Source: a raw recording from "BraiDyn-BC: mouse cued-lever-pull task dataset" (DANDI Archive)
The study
The dataset pairs wide-field calcium imaging of the mouse dorsal cortex with behavioural measurements while 25 mice learn, over 15 sessions, to pull a lever after a tone for water. The mice were also imaged at rest and, after training, under anaesthesia with sensory stimulation.

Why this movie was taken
It is one resting-state recording, before the first training day, of an awake head-fixed male (VG1-GC#60, VGluT1-Cre::Ai162, 108 days old). The lever is free to pull; there are no tones or rewards. No pulls or licks were detected; the load sensor registered body movement, with its highest 2 s mean at 26-28 s. Excitatory neurons express GCaMP6s, imaged through the intact skull: population activity, not single cells. Left panel: blue-excited fluorescence, fixed contrast. Right panel: blue minus violet dF/F (brighter = more active), relative to each pixel's 25th percentile in the clip, from -3.2% (black) to +15.7% (white), so zero is dark grey; some blood-flow signal remains on vessels. Olfactory bulbs at top, visual cortex at bottom, left hemisphere on the left. The clip is a 59.4 s excerpt, 199 frames about 0.3 s apart, each averaging 9 raw frames, which blurs faster events. Motion-corrected by the authors; no bleaching correction. Spatial scale not recorded. Not chosen for its content; may be uneventful.

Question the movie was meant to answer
How does activity vary across the dorsal cortex and over time in an awake mouse without a task, and does it relate to body movement?

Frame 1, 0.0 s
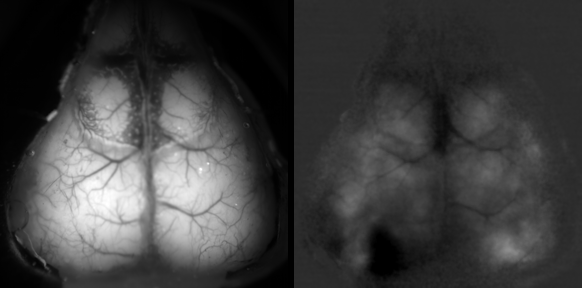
The dorsal cortex of this awake mouse is a pair of connected sheets: frontal motor areas behind the olfactory bulbs, somatosensory areas further back and to the sides, retrosplenial cortex along the posterior midline, and visual areas at the back. Spiking opens calcium channels in VGluT1-expressing excitatory neurons, and GCaMP6s brightens as it binds the calcium. Each pixel pools many cell bodies, dendrites and axons, and the sensor's slow decay stretches brief bursts towards a second. In other awake mice, callosal and thalamic connections tend to co-activate matching areas in both hemispheres, while arousal and movement drive broad activation. With no tones or rewards here, the recording tests how much patterned activity the cortex generates on its own and whether movement changes it.

At the start the cortex is modestly and unevenly active. Both frontal areas and the left lateral somatosensory cortex sit somewhat above their low reference, with weaker signal near the posterior midline. The hemispheres differ most posteriorly: right visual cortex holds the strongest patch, while a sharply bounded left posterior patch falls below the scale. The dip is about as deep in the blue-excited fluorescence before correction, with almost no change in the calcium-insensitive violet signal, so the blood correction does not create it. A local drop in excitatory activity is the likelier reading.

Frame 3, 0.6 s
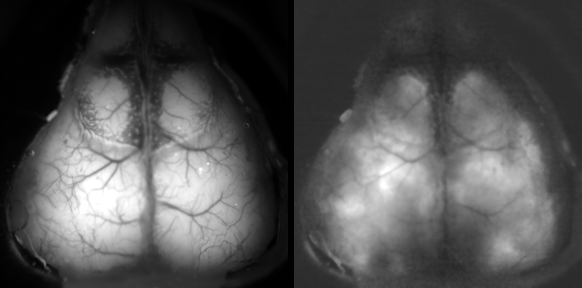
Excitatory neurons across both hemispheres enter a shared burst of activity. The rise is modest by 0.3 s and much stronger by 0.6 s, spreading through frontal motor and somatosensory cortex. It is strongest on the left, with hotspots in central and lateral somatosensory cortex, probably limb or trunk and whisker territories. Retrosplenial and medial visual cortex lag, and the right visual patch changes much less, so this is not a uniform gain. Callosal, thalamic and arousal inputs could recruit both sides together. The load sensor reads 1.3 times its session average over the first 2 s, so a body movement is plausible too, though its order relative to the burst is not resolved. The violet signal hardly changes while cortex brightens by about 6%, so motion or light adds little.

The dark left posterior patch shrinks and nearly reaches its surroundings within 0.6 s, in the uncorrected fluorescence as well. That argues against a fixed optical defect and is fast for blood flow alone, so a brief neural dip ended by the burst is likelier.

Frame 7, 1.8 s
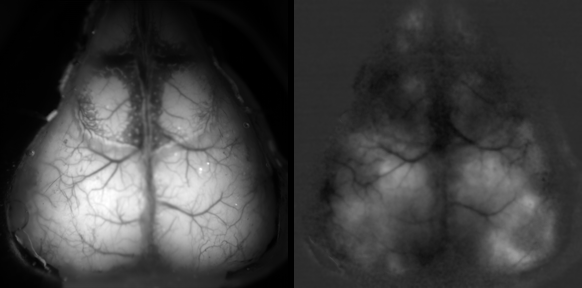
The shared burst peaks near 0.9 s, most strongly in left central somatosensory cortex, then collapses within a second. Frontal motor areas fall fastest, nearing or dropping below reference by 1.8 s, while parts of somatosensory cortex stay moderately active on both sides. Nearly all areas crest together, so the regions differ mainly in how long they keep firing. Excitatory firing probably dropped soon after the peak, with GCaMP6s decay stretching the tail.

Activity also shifts. The olfactory bulbs brighten late, most around 1.2-1.5 s and more on the left, perhaps through a sniff exciting mitral and tufted cells. Right posterior-lateral cortex outlasts much of the rest, forming a ring around a dimmer core, probably in visual and neighbouring areas, and now matches central somatosensory cortex in strength.

Large surface vessels darken relative to tissue, and the violet signal falls by about 5% over central somatosensory cortex by 1.8 s, a delayed blood-volume response to the firing. What the correction misses may deepen the apparent frontal fall.

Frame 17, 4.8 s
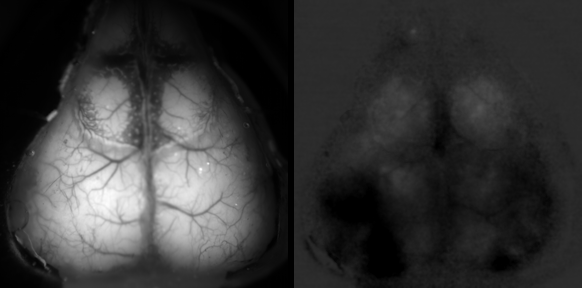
Activity moves backward and then forward through the cortex, with different areas peaking in turn. As the somatosensory response fades, right posterior-lateral cortex fills in the dim core of its ring by 2.7 s. The matching left area joins by 3.3 s, and at 3.6 s both visual areas flash together to about 8%, then fall almost to reference by 3.9 s. So brief a paired event suggests synchronized firing through shared thalamic or callosal input; slight vessel-edge relief hints at a tiny brain shift, which could not produce such broad patches. The patches dim from the centre, leaving rings, perhaps because primary visual cortex quiets before the higher visual areas around it. Frontal motor areas then rise modestly on both sides by 4.2-4.5 s.

Left posterior cortex falls below the scale, from a spot at 4.2 s to a broad, sharp-edged patch at 4.8 s, with a small counterpart on the right. It is equally deep before blood correction and does not follow vessels. This return of the opening dip, as the load sensor sinks to 0.4 of its average, favours locally synchronized silence in excitatory neurons.

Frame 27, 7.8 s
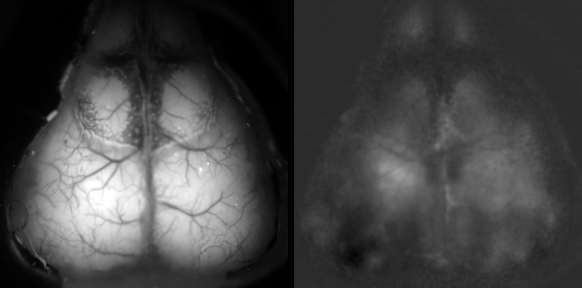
Cortical excitatory neurons pass through a widespread lull and then fire together again. By 5.7 s the dip has spread from left posterior cortex across most of both hemispheres, sparing mainly the frontal motor cores and parts of left lateral cortex. Excitatory firing probably fell broadly: most of the depth is already present before blood correction, and the animal is unusually still (load sensor 0.4 of its average over 4-6 s). Left posterior cortex swings from below scale to active and back between 4.8 and 5.7 s, too fast for blood flow alone.

Most areas recover by 6.3 s. Small foci build in left central somatosensory and right posterior-lateral cortex, and both olfactory bulbs brighten by 7.2 s, before the wider burst; sniffing with rising arousal is plausible. By 7.8 s somatosensory cortex is active bilaterally, again strongest on the left, suggesting a recurring network pattern, and movement picks up as well (1.4 over 6-8 s). Cortex flanking the central midline stays quieter, probably anterior retrosplenial; the bright midline line follows the venous sinus and brightens in the violet signal too, so it is vascular or motion-related.

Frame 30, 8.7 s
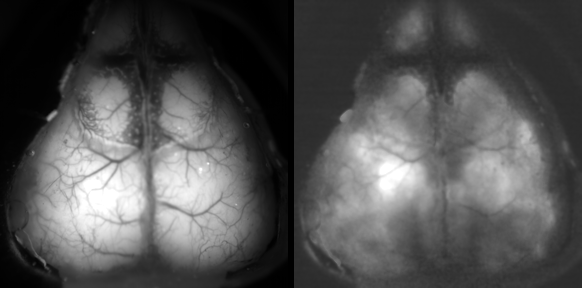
Excitatory neurons across the dorsal cortex build the second shared burst in two steps. Most areas rise sharply by 8.1 s and hold nearly level at 8.4 s, then somatosensory cortex climbs again by 8.7 s. Left central somatosensory cortex, the first to rise, now reaches the top of the scale, joined by left anterior-lateral cortex and a weaker matching region on the right. The renewed climb suggests a second round of firing, since slow GCaMP6s decay alone would not produce it. The repeated left-sided focus could reflect limb feedback or a favoured recurrent circuit; the load sensor averages 1.9 times its session mean over 8-10 s, so the animal moves strongly around this burst and limb feedback is a real candidate.

Frontal motor cortex rises mainly in the first step, while retrosplenial and medial visual cortex remain weaker. The returned left posterior dip largely vanishes by 8.1 s, as in the first burst, so shared excitation or arousal may end this local quiet state. The sinus line fades by 8.4 s while cortex stays active, supporting its non-neural origin.

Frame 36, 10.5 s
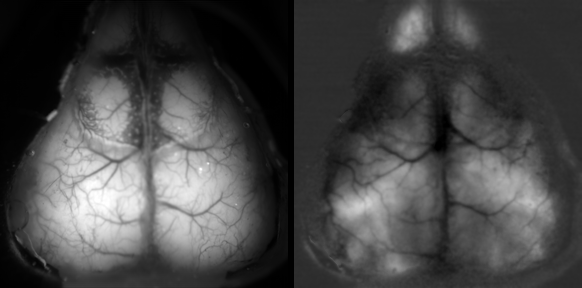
The second burst crests and hands activity backward, much as the first did. Frontal motor cortex peaks near 9.0 s and declines first. Left central somatosensory cortex stays at the top of the scale until about 9.3 s and fades through 9.9 s, while its right counterpart holds on longer. As they fade, left posterior-lateral cortex strengthens in patches and by 10.5 s rivals the right lateral strip. After the first burst the right side led, so the backward shift recurs but the favoured hemisphere does not. This suggests a common network route, through corticocortical or thalamic links, with variable local excitability.

The olfactory bulbs dip at 9.0-9.3 s, then brighten to their strongest yet, more on the left, while cortex falls. This separate timing fits a sniff-driven input better than spread of the cortical burst.

Surface vessels and the midline sinus darken from about 9.3 s, over a second after the burst began, as expected for a blood-volume rise following neural activity. Lateral frontal cortex falls below reference alongside, so part of its drop may be vascular.

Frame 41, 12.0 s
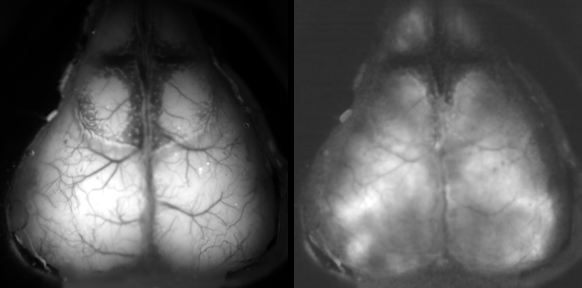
Excitatory neurons begin a third shared burst, only about 3 s after the second peaked. Cortical activity ebbs through 11.1-11.4 s, but a left posterior-lateral focus, probably posterior whisker cortex or its border with visual areas, never goes quiet. By 11.7 s activity rises on both sides, and by 12.0 s it is strong in somatosensory cortex and along the right posterior-lateral rim. Persistent firing in that focus may have helped re-ignite the network, though a common thalamic or arousal drive could explain the near-simultaneous rise. Lateral frontal cortex, below reference until 11.4 s, recovers late; posterior medial cortex again rises less.

The olfactory bulbs fade sharply by 11.1 s and recover only slightly, so bulb activation does not reliably precede a burst.

Vessels and sinus lose most of their darkness by about 11.1 s. The violet signal recovers over tissue as well as vessels between 10.2 and 11.4 s, so this was a genuine swing in blood absorption, though it relaxes quickly and movement may have helped. The sinus brightens again at 12.0 s, in violet too, which suggests that a small movement or vascular change accompanies this burst.

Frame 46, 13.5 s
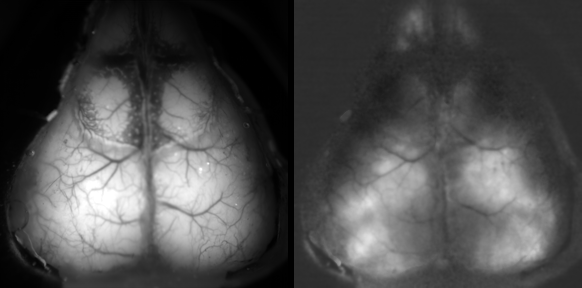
The third burst peaks and activity again lasts longest at the back, as in the first two, so this front-to-back fading is probably a recurring property of the network. Somatosensory cortex crests at about 12.3-12.6 s, this time almost equally on both sides. Frontal motor cortex crests at 12.0 s and is already dropping by 12.6 s; its lateral parts reach or pass below reference by 13.5 s. The left somatosensory response then fades while the right stays strong, and left posterior-lateral cortex intensifies around 12.9-13.2 s. Right posterior cortex, already strong at 12.0 s, dips and fills in again, probably in visual and adjoining areas. The matching shifts could reflect corticocortical spread or staggered thalamic drive. Medial posterior cortex stays weaker, so the route runs mainly along the lateral side. The load sensor averages 2.0 over 12-14 s, so this burst too coincides with body movement.

The olfactory bulbs hold near 5% as frontal cortex falls, more on the left, again keeping their own timing.

The midline sinus darkens sharply at 12.6 s and recovers by 12.9 s, too briefly for a blood-volume response; movement or imperfect correction is likelier. Surface vessels stay darker than tissue, so a slower vascular contribution to the frontal drop remains possible.

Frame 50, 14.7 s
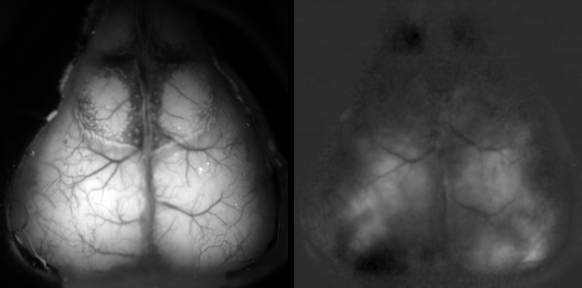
The third burst winds down as excitatory firing declines, and the regions now separate. Somatosensory cortex on both sides fades slowly enough to fit GCaMP6s decay after firing drops. Right posterior cortex holds on longer, dimming from its core by 14.7 s while its lateral and posterior rim stays active, the ring seen earlier. Lateral frontal cortex returns towards reference as the rest fades, so its undershoot is ending.

Left posterior cortex, probably visual, instead collapses: activity shrinks to a small focus by 14.4 s, and a deep dip fills the area just behind it by 14.7 s. This again follows strong activation, so neurons there may fall silent after a burst. The dip area falls over about 0.9 s, from 6.5% at 13.8 s to -2.1%, and just as far before blood correction, with no violet change. The fall is therefore not made by the correction, and local silence remains the better explanation. The load sensor drops to 0.7 here, so it also coincides with the animal settling.

The olfactory bulbs swing from bright at 13.8 s to below reference at 14.7 s, more on the left, perhaps between sniffs. Their coincident dip could also point to a shared optical or movement cause.

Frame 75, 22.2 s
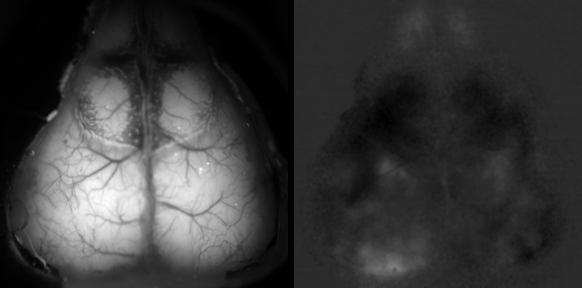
The dorsal cortex moves from large shared bursts into a quieter state with smaller, more local events, as body movement falls to average or below. By 15.9 s somatosensory activity has ebbed while anterolateral frontal cortex brightens on both sides. From 16.5 s excitatory neurons in central somatosensory cortex, probably limb and trunk territories, fire in nearly mirror-image patches, left isolated by 17.1 s with frontal and most posterior cortex low. This suggests callosal or shared thalamic drive without broad arousal. The patches shrink to small foci by 19.8 s.

A different pairing follows. Around 20.4 s oblique strips of anterolateral frontal cortex fire on both sides together with visual cortex, while limb/trunk cortex stays quiet. In other mice anterolateral frontal cortex fluctuates most at rest, under low arousal (PMC10592480), and the load sensor reads only 0.6 here.

After a weak, broad pulse at 21.3-21.6 s, frontal motor and lateral cortex drop below reference by 22.2 s, while left visual cortex, silent at 14.7 s, becomes the strongest area and its right counterpart dims. The frontal drop is mostly present before blood correction, so reduced firing is likelier than delayed blood flow.

The olfactory bulbs are brighter when frontal cortex is low (17.1, 22.2 s) and dim at 20.4 s, so breathing may link them, though a shared optical cause remains possible.

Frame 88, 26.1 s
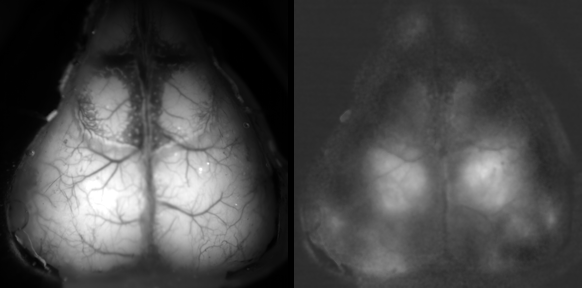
Excitatory neurons in central somatosensory cortex fire in repeated paired pulses, and the last grows into a strong burst as the animal starts to move. Mirror-image patches, probably limb and trunk territories, rise by 22.8 s, fade by 24.0 s, partly return by 24.9 s and ebb again by 25.5 s, when the left nearly disappears but the right persists. Frontal cortex stays low through the first pulses and the load sensor is near or below average, so the pair can activate without broad recruitment, probably through shared thalamic or callosal input.

By 25.5 s medial frontal motor cortex climbs back to reference, and by 26.1 s both somatosensory patches are strongly active, with weaker lateral and posterior activity. This coincides with the start of the sensor's strongest movement window (26-28 s), fitting limb feedback, motor signals and arousal. The paired rise is under way by 25.8 s, but 2 s sensor averages leave the order unresolved.

At 24.0 s frontal cortex is low while the olfactory bulbs sit only near reference, which weakens the opposing relationship I suggested.

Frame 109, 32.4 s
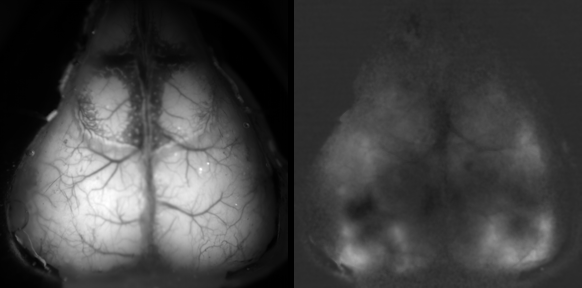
During the strongest movement window, excitatory activity widens from the paired limb/trunk patches to much of the dorsal cortex. By 27.0 s medial frontal motor cortex, lateral somatosensory cortex (probably whisker territory) and both olfactory bulbs are active. By 28.2 s the strongest activity lies in posterior-lateral cortex, probably visual areas, while frontal cortex has already dimmed. This front-to-back order matches the earlier bursts, so movement probably engages an existing network route through motor signals, touch feedback and arousal. The limb/trunk patches also fire a second time at 27.9-28.2 s, together with visual cortex, so the late phase is a fresh joint activation as well as backward spread; the load sensor stays high (1.8 over 28-30 s). The bulbs fit a bout of sniffing, then fall below reference by 30.3 s.

Most areas collapse by 29.4 s, but visual areas rise again on both sides by 30.3 s without central somatosensory cortex, suggesting their own thalamic or recurrent drive. By 32.4 s they fragment around quiet cores. The left dip just ahead of them deepens in place from 31.2 s, slowly enough for reduced firing, though delayed blood flow could contribute.

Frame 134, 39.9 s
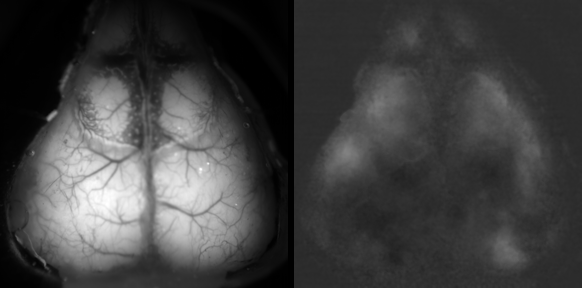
Excitatory activity shifts from visual cortex to a medial network that was weak in the earlier bursts, and then to lateral frontal and somatosensory cortex. Visual areas dominate at 33.6 s, and vessel edges there suggest a small brain shift. Retrosplenial cortex joins on the left by 33.9 s, and after a lull at 34.8 s it is active along both sides of the midline by 35.4-36.0 s, continuous with visual cortex. By 36.6-37.5 s medial frontal motor cortex and lateral somatosensory cortex (probably whisker territory) are prominent on both sides, while the central limb/trunk areas stay low. In other mice, retrosplenial, visual and medial frontal areas are strongly interconnected and often co-activate at rest. The load sensor is below average throughout (0.7-0.8), so this is probably an internally generated state needing little limb feedback.

The pattern collapses by 38.7 s, leaving mainly a right visual focus. By 39.6-39.9 s anterolateral frontal and lateral somatosensory cortex rise on both sides while retrosplenial cortex quiets, perhaps with whisker or orofacial activity, or as the frontal fluctuations other mice show at rest (PMC10592480). This largely back-to-front progression shows that the front-to-back route I proposed is not fixed.

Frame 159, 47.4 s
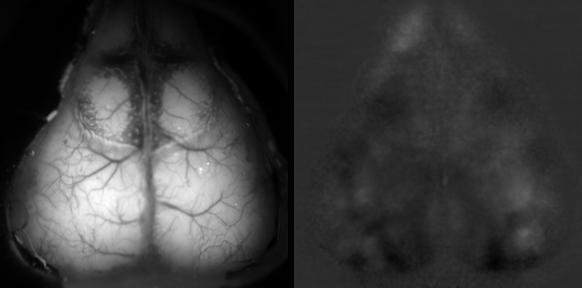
Lateral somatosensory activity passes backward and inward, then posterior cortex falls into deep but interrupted quiet states. By 41.1 s excitatory neurons fire in lateral somatosensory cortex on both sides, probably whisker territory, and by 42.3 s activity lies further back, reaching medially toward parietal areas. Both olfactory bulbs reach a strong peak at 42.3 s and stay bright at 43.8 s as cortex fades. The load sensor is above average (1.5, then 1.3), so whisking with sniffing during a bout of movement would explain this pairing, though neither is seen.

The sensor then drops to 0.4. Anterolateral frontal cortex fires in paired strips at 44.4 s, and visual cortex falls below the scale on both sides by 44.7-45.0 s as the bulbs go dark. Left visual neurons fire again at 45.3-45.6 s while the right stays low, and a second paired dip forms by 46.2 s, shrinking by 47.4 s as right posterior-lateral neurons reactivate. The silences are therefore repeated and brief rather than one lasting state. Most of their depth is present before blood correction, which favours real network silence, although bright vessel lines at 45.0 s show some residual blood or motion signal. Visual areas had been only weakly active beforehand, so a strong local burst is not required for the dip, as I had suggested.

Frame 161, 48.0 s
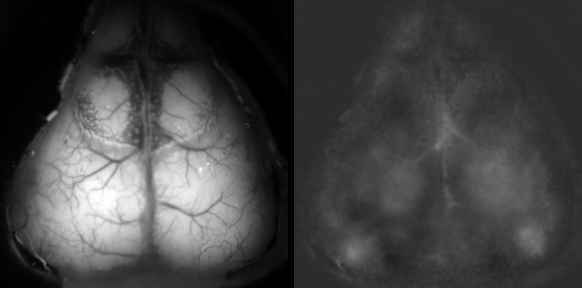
The posterior quiet state breaks up as excitatory neurons start firing together again, first in small posterior-lateral foci and then in central somatosensory cortex. The right focus, probably in lateral visual areas, becomes compact and brighter by 47.7 s. Its weaker left counterpart catches up by 48.0 s, which fits callosal or shared thalamic recruitment. Most other cortex is flat or slightly lower at 47.7 s, and the left medial visual dip even widens. Then, within 0.3 s, paired limb/trunk patches rise, broader on the right, and both dips fill most of the way to reference. This supports the earlier idea that shared excitation or arousal ends the local silence.

The midline sinus and its joining veins brighten at the same moment, and the calcium-insensitive violet signal rises over the sinus too. A small movement or change in blood absorption therefore probably accompanies the onset, though it does not explain the paired patches, which do not follow vessels and rise far more than the violet signal. The olfactory bulbs fade as cortex rises, so this onset lacks a matching bulb response.

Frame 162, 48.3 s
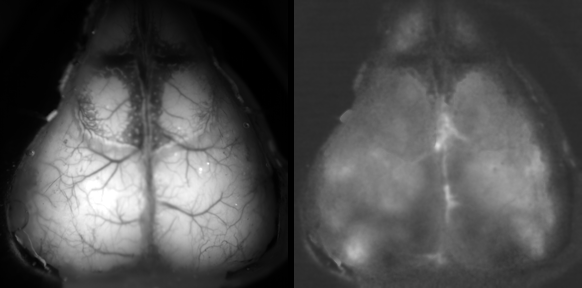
Excitatory neurons across most of the dorsal cortex now join the burst that began in the paired limb/trunk patches. Within 0.3 s frontal motor cortex rises on both sides, and lateral somatosensory cortex (probably whisker territory) brightens as a left focus and a broad right strip. The right posterior-lateral focus merges into that strip, while its left counterpart stays compact and grows stronger. Medial visual and retrosplenial cortex rise least, as in the first three bursts, so the network again recruits itself mainly along frontal and lateral routes. Such near-simultaneous recruitment fits thalamic or arousal drive better than slow spread from one focus, and the load sensor rises above average in this window (1.3 over 48-50 s).

The olfactory bulbs now brighten too, more on the left, so the bulb response I called missing was only delayed.

The sinus and its tributaries brighten further, in violet as well as blue light and opposite to the darkening expected from a blood-volume increase, so movement or a brief vascular change acts there. Over cortex the violet signal does not rise further, so it adds little to the overall burst.

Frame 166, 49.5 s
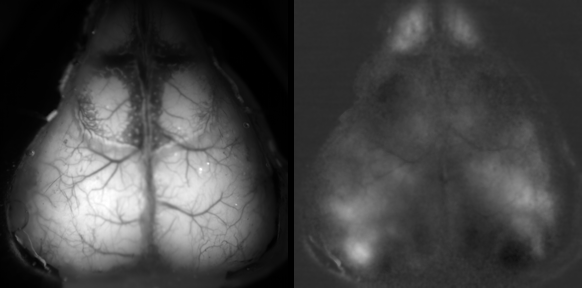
The burst crests and moves backward, repeating the front-to-back sequence of the first three. Somatosensory cortex peaks on both sides at 48.6 s, with frontal motor cortex. Lateral frontal cortex then fades first on the left and falls below reference by 49.5 s. Activity contracts into oblique bands running from parietal to posterior-lateral cortex on both sides. The left posterior-lateral focus, after dimming at 48.9 s, brightens to its strongest, so neurons there are probably firing anew rather than showing GCaMP6s decay.

The matching right posterior area does the reverse: a dip visible at 48.6 s deepens steadily beside still-active cortex. Shared excitation therefore interrupts this local quiet state only briefly, rather than reliably ending it as I suggested.

The olfactory bulbs climb throughout as cortex falls, consistent with sniffing on their own timing.

The sinus brightening vanishes within 0.3 s, favouring movement or correction error; surface vessels then darken, so delayed blood flow may deepen the frontal drop.

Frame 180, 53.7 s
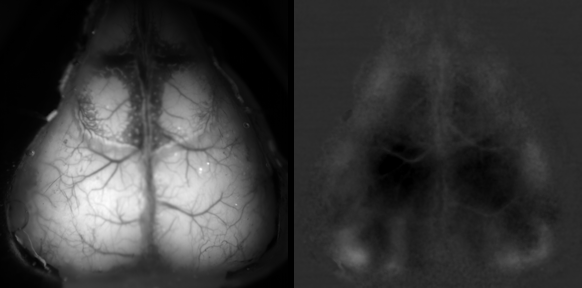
The limb/trunk somatosensory areas, which earlier fired as mirror-image pairs, now fall quiet as a pair while the animal is still (load sensor 0.5 over 50-52 s, then 0.8). Frontal motor cortex drops below reference by 50.1 s, then central somatosensory cortex goes dark on both sides by 50.7-51.0 s, just as frontal cortex rebounds. That rapid recovery makes delayed blood flow a weaker explanation for the frontal drop than I suggested.

Behind the dips, visual cortex fires hard. At 50.7 s left visual cortex flashes from 5% to 13%, with a weaker right response, and halves again within 0.3 s. So short and broad an event points to synchronized firing; vessel edges show slight brain motion with it, but the violet signal does not rise. By 51.6 s right posterior-lateral neurons have filled in their dip and match the left.

The central dips nearly vanish by 52.2 s, then return larger by 53.7 s, deepest on the left, with no strong local burst beforehand. About a third of their depth comes from a rise in violet, a fall in blood absorption; the rest fits synchronized withdrawal of thalamic, callosal or limb-related drive. The bulbs brighten briefly around 52.5-53.4 s.

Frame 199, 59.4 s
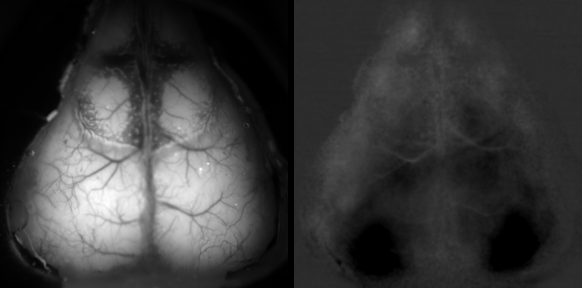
Visual cortex now alternates between firing and near-silence without a shared burst, while the load sensor stays below average (0.6-0.8). Paired anterolateral frontal strips fire at 54.3 s, and both visual areas collapse below the scale by 54.6 s, right after being active. Left visual and retrosplenial cortex fire again by 55.5 s while right visual cortex stays low, so the hemispheres can switch independently. At 56.4-56.7 s the frontal strips return, extending back toward lateral somatosensory cortex, while the limb/trunk areas stay low. Orofacial or whisker activity could drive them, but anterolateral frontal cortex also fluctuates in other mice at rest without any discernible movement (PMC10592480).

After a lull at 57.6 s, both visual areas form active rings by 58.5 s, then fall silent by 59.4 s. The new dips cover the rings' cores, so silence may spread outward from primary visual cortex. This cycling fits fluctuating thalamic drive or recurrent fatigue after firing. The dips are at least as deep before blood correction, are symmetrical and ignore vessels, which favours neurons over blood flow, though vessel edges at 58.5 s hint at brain motion.

The left olfactory bulb brightens as visual cortex falls. Over the minute, whole-cortex activity rose and fell with body movement (correlation 0.70 over the 2 s averages), whereas these local visual and frontal events occurred mostly while the animal was quiet.

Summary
Excitatory neurons in the dorsal cortex fire as linked populations, probably coordinated by callosal, corticocortical and thalamic connections and by arousal. GCaMP6s reports their pooled calcium, slowed by the sensor's decay.

Four broad bursts crest near 0.9, 9, 12.5 and 48.6 s. Most areas rise within about half a second of each other; frontal motor cortex fades first, and activity persists or re-fires in posterior-lateral cortex. A fifth sequence, during the strongest movement window, runs from paired limb/trunk areas (26.1 s) to posterior-lateral cortex (28.2 s), where the limb/trunk areas fire again too.

Between bursts, smaller networks take turns: mirror-image limb/trunk patches (16.5-17.1, 22.8-24.9 s), anterolateral frontal strips (20.4, 39.6, 44.4, 54.3, 56.7 s), visual cortex (brief flashes at 3.6 and 50.7 s; 30.3-33.6 s), retrosplenial with visual and medial frontal cortex (35.4-37.5 s), and lateral somatosensory cortex (41.1 s). Visual cortex repeatedly falls below its reference, on the left at 0 and 14.7 s, mainly on the left at 4.8 s, and on both sides at 5.7, 45.0, 46.2, 54.6 and 59.4 s. Area names are inferred from position. Residual blood and motion signals contribute, mainly on vessels.

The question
Largely answered for variation. Activity ranges from broad but uneven bursts (8.7 s) through confined patches with low frontal cortex (22.2 s) and small posterior foci (47.4 s) to paired visual silence (59.4 s), changing within a second and often, but not always, matched across hemispheres.

It does relate to body movement. Averaged over the load sensor's 2 s windows, whole-cortex activity correlates with movement at 0.70, more than for any of the other 29 circular time shifts, and equally without the strongest window. All five bursts fall in above-average windows (1.3-2.5). The link is strongest in central limb/trunk cortex (0.74-0.75) and weaker in lateral frontal (0.27-0.44) and visual cortex (0.41-0.45). Three other awake clips of the dataset, which include lever pulls, give 0.70-0.94. It is weaker in the rest of the clip (0.44 after 16 s without 26-30 s), and many patterns, including the frontal strips and most visual dips, occur in average or below-average windows. The 2 s averages cannot show order or cause.

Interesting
1. Visual cortex falls into deep, sharply bounded dips, sometimes one-sided and mostly when the animal is still. They are as deep or nearly so in fluorescence before blood correction, so they are probably local silent states in awake cortex, perhaps from withdrawn thalamic drive. I am fairly confident they are neural; the mechanism is a guess. Some visual events also fall by more than half within 0.3 s, fast for GCaMP6s, and similar falls occur in other awake mice of the dataset. Test with electrode recordings, eye tracking and GFP controls.

2. Broad bursts, which come with movement, fade from front to back along a lateral route, whereas the quiet 36.0-39.9 s episode starts medially and runs largely back to front. Anterolateral frontal strips likewise appear mostly at rest, as reported in other mice (PMC10592480). This could reflect two network modes, one tied to movement and one to rest. The fading order is fairly secure here; its mechanism is a guess. Test by measuring lags against the full sensor trace and face video at the raw frame rate, then silencing frontal or somatosensory cortex.

3. The olfactory bulbs brighten in episodes often more on the left, with variable timing relative to cortex but more in moving windows (correlation 0.65-0.67). This could be sniff-driven mitral and tufted cell activity during movement or arousal; confidence is low to moderate, since optical or blood artefacts remain possible. Test with nasal airflow recording and naris block.

